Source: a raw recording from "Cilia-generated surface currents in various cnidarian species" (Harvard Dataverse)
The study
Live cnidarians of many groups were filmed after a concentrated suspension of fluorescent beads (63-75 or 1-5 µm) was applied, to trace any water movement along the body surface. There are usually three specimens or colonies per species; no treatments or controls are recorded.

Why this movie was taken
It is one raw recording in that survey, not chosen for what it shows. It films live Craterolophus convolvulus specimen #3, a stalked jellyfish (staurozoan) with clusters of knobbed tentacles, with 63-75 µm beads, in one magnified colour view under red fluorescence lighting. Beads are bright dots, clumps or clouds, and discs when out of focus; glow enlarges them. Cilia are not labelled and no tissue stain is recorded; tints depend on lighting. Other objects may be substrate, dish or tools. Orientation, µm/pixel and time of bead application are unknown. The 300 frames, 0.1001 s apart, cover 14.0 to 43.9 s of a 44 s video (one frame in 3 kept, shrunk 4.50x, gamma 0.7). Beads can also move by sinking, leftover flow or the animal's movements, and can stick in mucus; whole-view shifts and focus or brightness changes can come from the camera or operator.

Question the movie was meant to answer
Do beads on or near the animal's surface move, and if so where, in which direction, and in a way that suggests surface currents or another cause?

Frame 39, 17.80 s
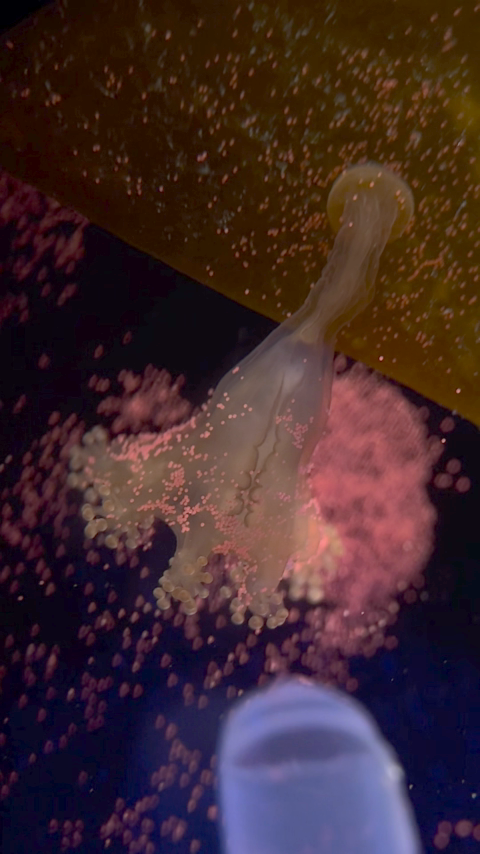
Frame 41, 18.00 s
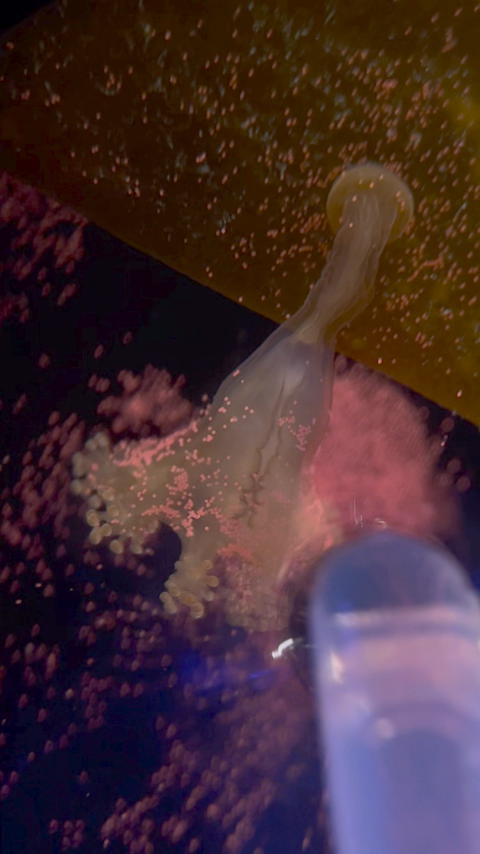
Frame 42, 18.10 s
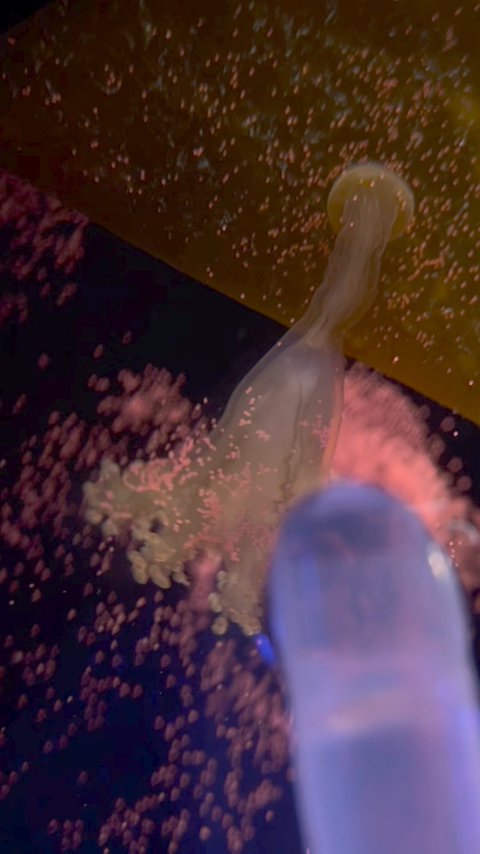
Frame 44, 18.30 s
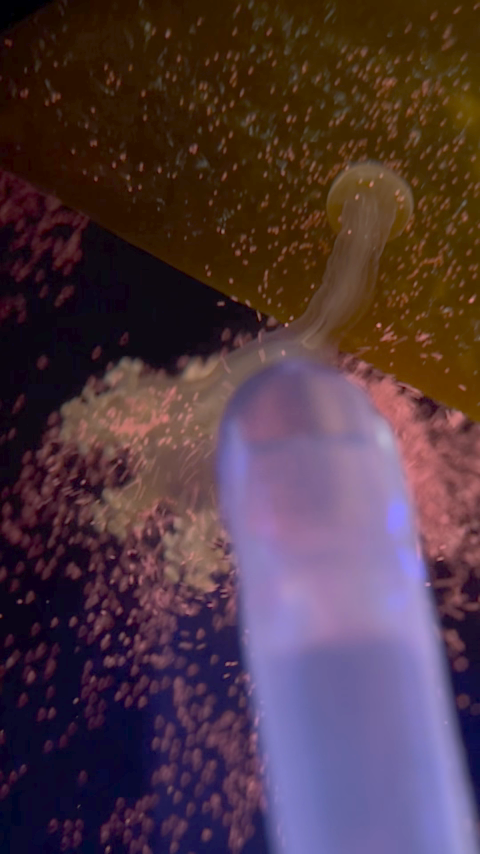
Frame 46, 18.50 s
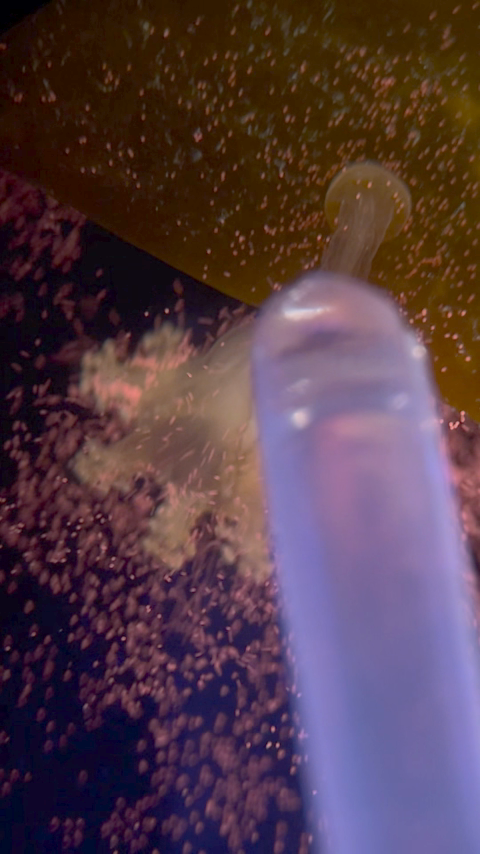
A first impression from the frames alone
Two nearly identical one-sided twitches about 16.5 s apart, with the stirring between them. Seen: at about 15.9-16.4 s and again by 32.5 s, the same side of the rim jerks and the other arms swing toward it by similar amounts, while neck, stalk and pedal disc hold still. Deeper or distant beads do not jump, which argues against camera shift or a broad push of water. Known: the coronal muscle of this species is divided between the arms (PMC5088631). Inference: one motor sector may fire as a unit, possibly from a local pacemaker. Tool contact cannot explain the first twitch. An unseen cue such as the operator's shadow or a vibration remains possible, and two events do not establish a rhythm.

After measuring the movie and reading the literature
Stalked jellyfish makes two near-identical one-sided twitches
One stalked jellyfish out of three filmed twice jerked its arms toward the same side within half a second in almost the same way, with a slower similar swing in between, which is an ordinary kind of muscle movement for these animals and whose trigger is unknown.

What cannot be tested comes first: this movie has no stimulus control, no muscle or nerve recording and one view, so neither a motor sector nor a pacemaker can be shown. What can be shown is the movement itself, in one animal of three.

The animal hangs from a leaf by its pedal disc. Optical flow shows a fast burst of the calyx in frames 21-25 and another starting between frames 185 and 186, when motion rises from 0.18 to 3.95 px per frame in a tenth of a second. The two displacement fields match (cosine 0.94, size ratio 1.01), and still match at 0.83 after rigid motion is removed. None of 22 other moving windows exceeds 0.62, though return movements run back along the same path (to -0.90). Leaf and disc shift by a fraction of a pixel, and beads respond weakly and late. The animal moved itself.

Four results qualify the first reader's account. A slower swing of the same pattern (cosine 0.87, equal size) lies between the two, after the tool is withdrawn, so 16.5 s is not a period. The first twitch was not clearly undisturbed: its slow lead-in starts at a frame where the disc steps by 0.27 px, more than in any of 171 quiet frames, and the view is jolted 0.2 s after it ends. That step may be a faint knock or the animal tugging its leaf. The second twitch has no such step and is the better candidate for a spontaneous act: one event. Third, rotation plus shift explains 63-71% of the motion. Fourth, the lower arm leads and the upper wall is last in both twitches, but the right margin is not clearly first.

The anatomy of this species, with coronal muscle in eight sections, one longitudinal band per arm and no longitudinal muscle in the peduncle, is consistent with a calyx bending on a still stalk. That is inference. A preferred bending axis would explain the similarity as well as a fixed sector.

Neither of two other specimens gives a clean repeat: one has a single right-sided jerk while water still flowed, the other none.

The source paper says staurozoans show sporadic contractions and muscular movements without describing sidedness or timing in the passages read. The nearest paper opened reports spontaneous bending of single and multiple arms in Haliclystus, and activity in that genus is called arrhythmic. What remains new is the measured repeat in one Craterolophus: a small addition to known behaviour. Long undisturbed filming from two angles would test the rest.

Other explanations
1. Camera or dish shift: steps are at most 0.3 px against 14-25 px arm motion; 0.01.
2. Bulk water push: beads do not move before the calyx; 0.02.
3. Response to an unseen cue: twitch 1 about 0.5, since an unusual small leaf/disc step coincides with the lead-in and a jolt follows 0.2 s after the end; the step may instead be the animal tugging its leaf. Twitch 2 about 0.15, no step. No brightness step in either. Dense beads lay on the right side in twitch 1, few in twitch 2.
4. Feeding or cleaning of beads: no transfer to the mouth seen; 0.25, compatible with the best explanation.
5. Whole-calyx swing from muscle near the neck: rotation fits 63-71%; against, upper wall is last and the peduncle lacks longitudinal muscle; 0.4.
6. Same posture giving the same image motion: return movements lie on the same axis (cosine to -0.90), so a preferred hinge of the body could produce the similarity without a fixed motor sector; 0.4, compatible with the best explanation.

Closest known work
Nearest opened: PMC10512941 (passages), Haliclystus sanjuanensis: 'Spontaneous bending of single and multiple arms was typically observed', often with bending or twisting of the stalk. Same: spontaneous partial bending. Left as new: in Craterolophus, timing at 0.1 s and the near-identical repeat in one animal.
PMC5088631 (opened, passages): anatomy of C. convolvulus; says spontaneous neuromuscular activity in Haliclystus is arrhythmic (Gwilliam 1960). Same: muscle layout that allows one-sided bending. Differs: fixed tissue.
PMC13111671 (opened, passages): source paper, sporadic contractions, no kinematics in passages read.
Gwilliam 1960, Westlake & Page 2017: not opened. PMC12079735: abstract opening only, hydrozoan model of regional responses.

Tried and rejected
View or dish shift as cause of the movement (a check failed): rejected by size. Light step or shadow: none seen on leaf, disc or dark background; small local shadows not excluded. Pure rotation, similarity or affine swing: 63-73%. My first reading that the right margin follows the other arms: withdrawn, mean speed shows it moves from the first frame. NCC tracking: lost the lower/right side in twitch 2. Rhythm: rejected. Specimen 1 at 277-279: view shake. Searches for Craterolophus behaviour: nothing.
Processing: one frame in three kept and 4.5x shrinking limit timing to 0.1 s and could hide order among arms; single view cannot separate shortening from tilting in depth; the excerpt starts at 14 s, so earlier disturbance is unknown; flow underestimates large jumps. None of these could create two large movements of the calyx against a still leaf.

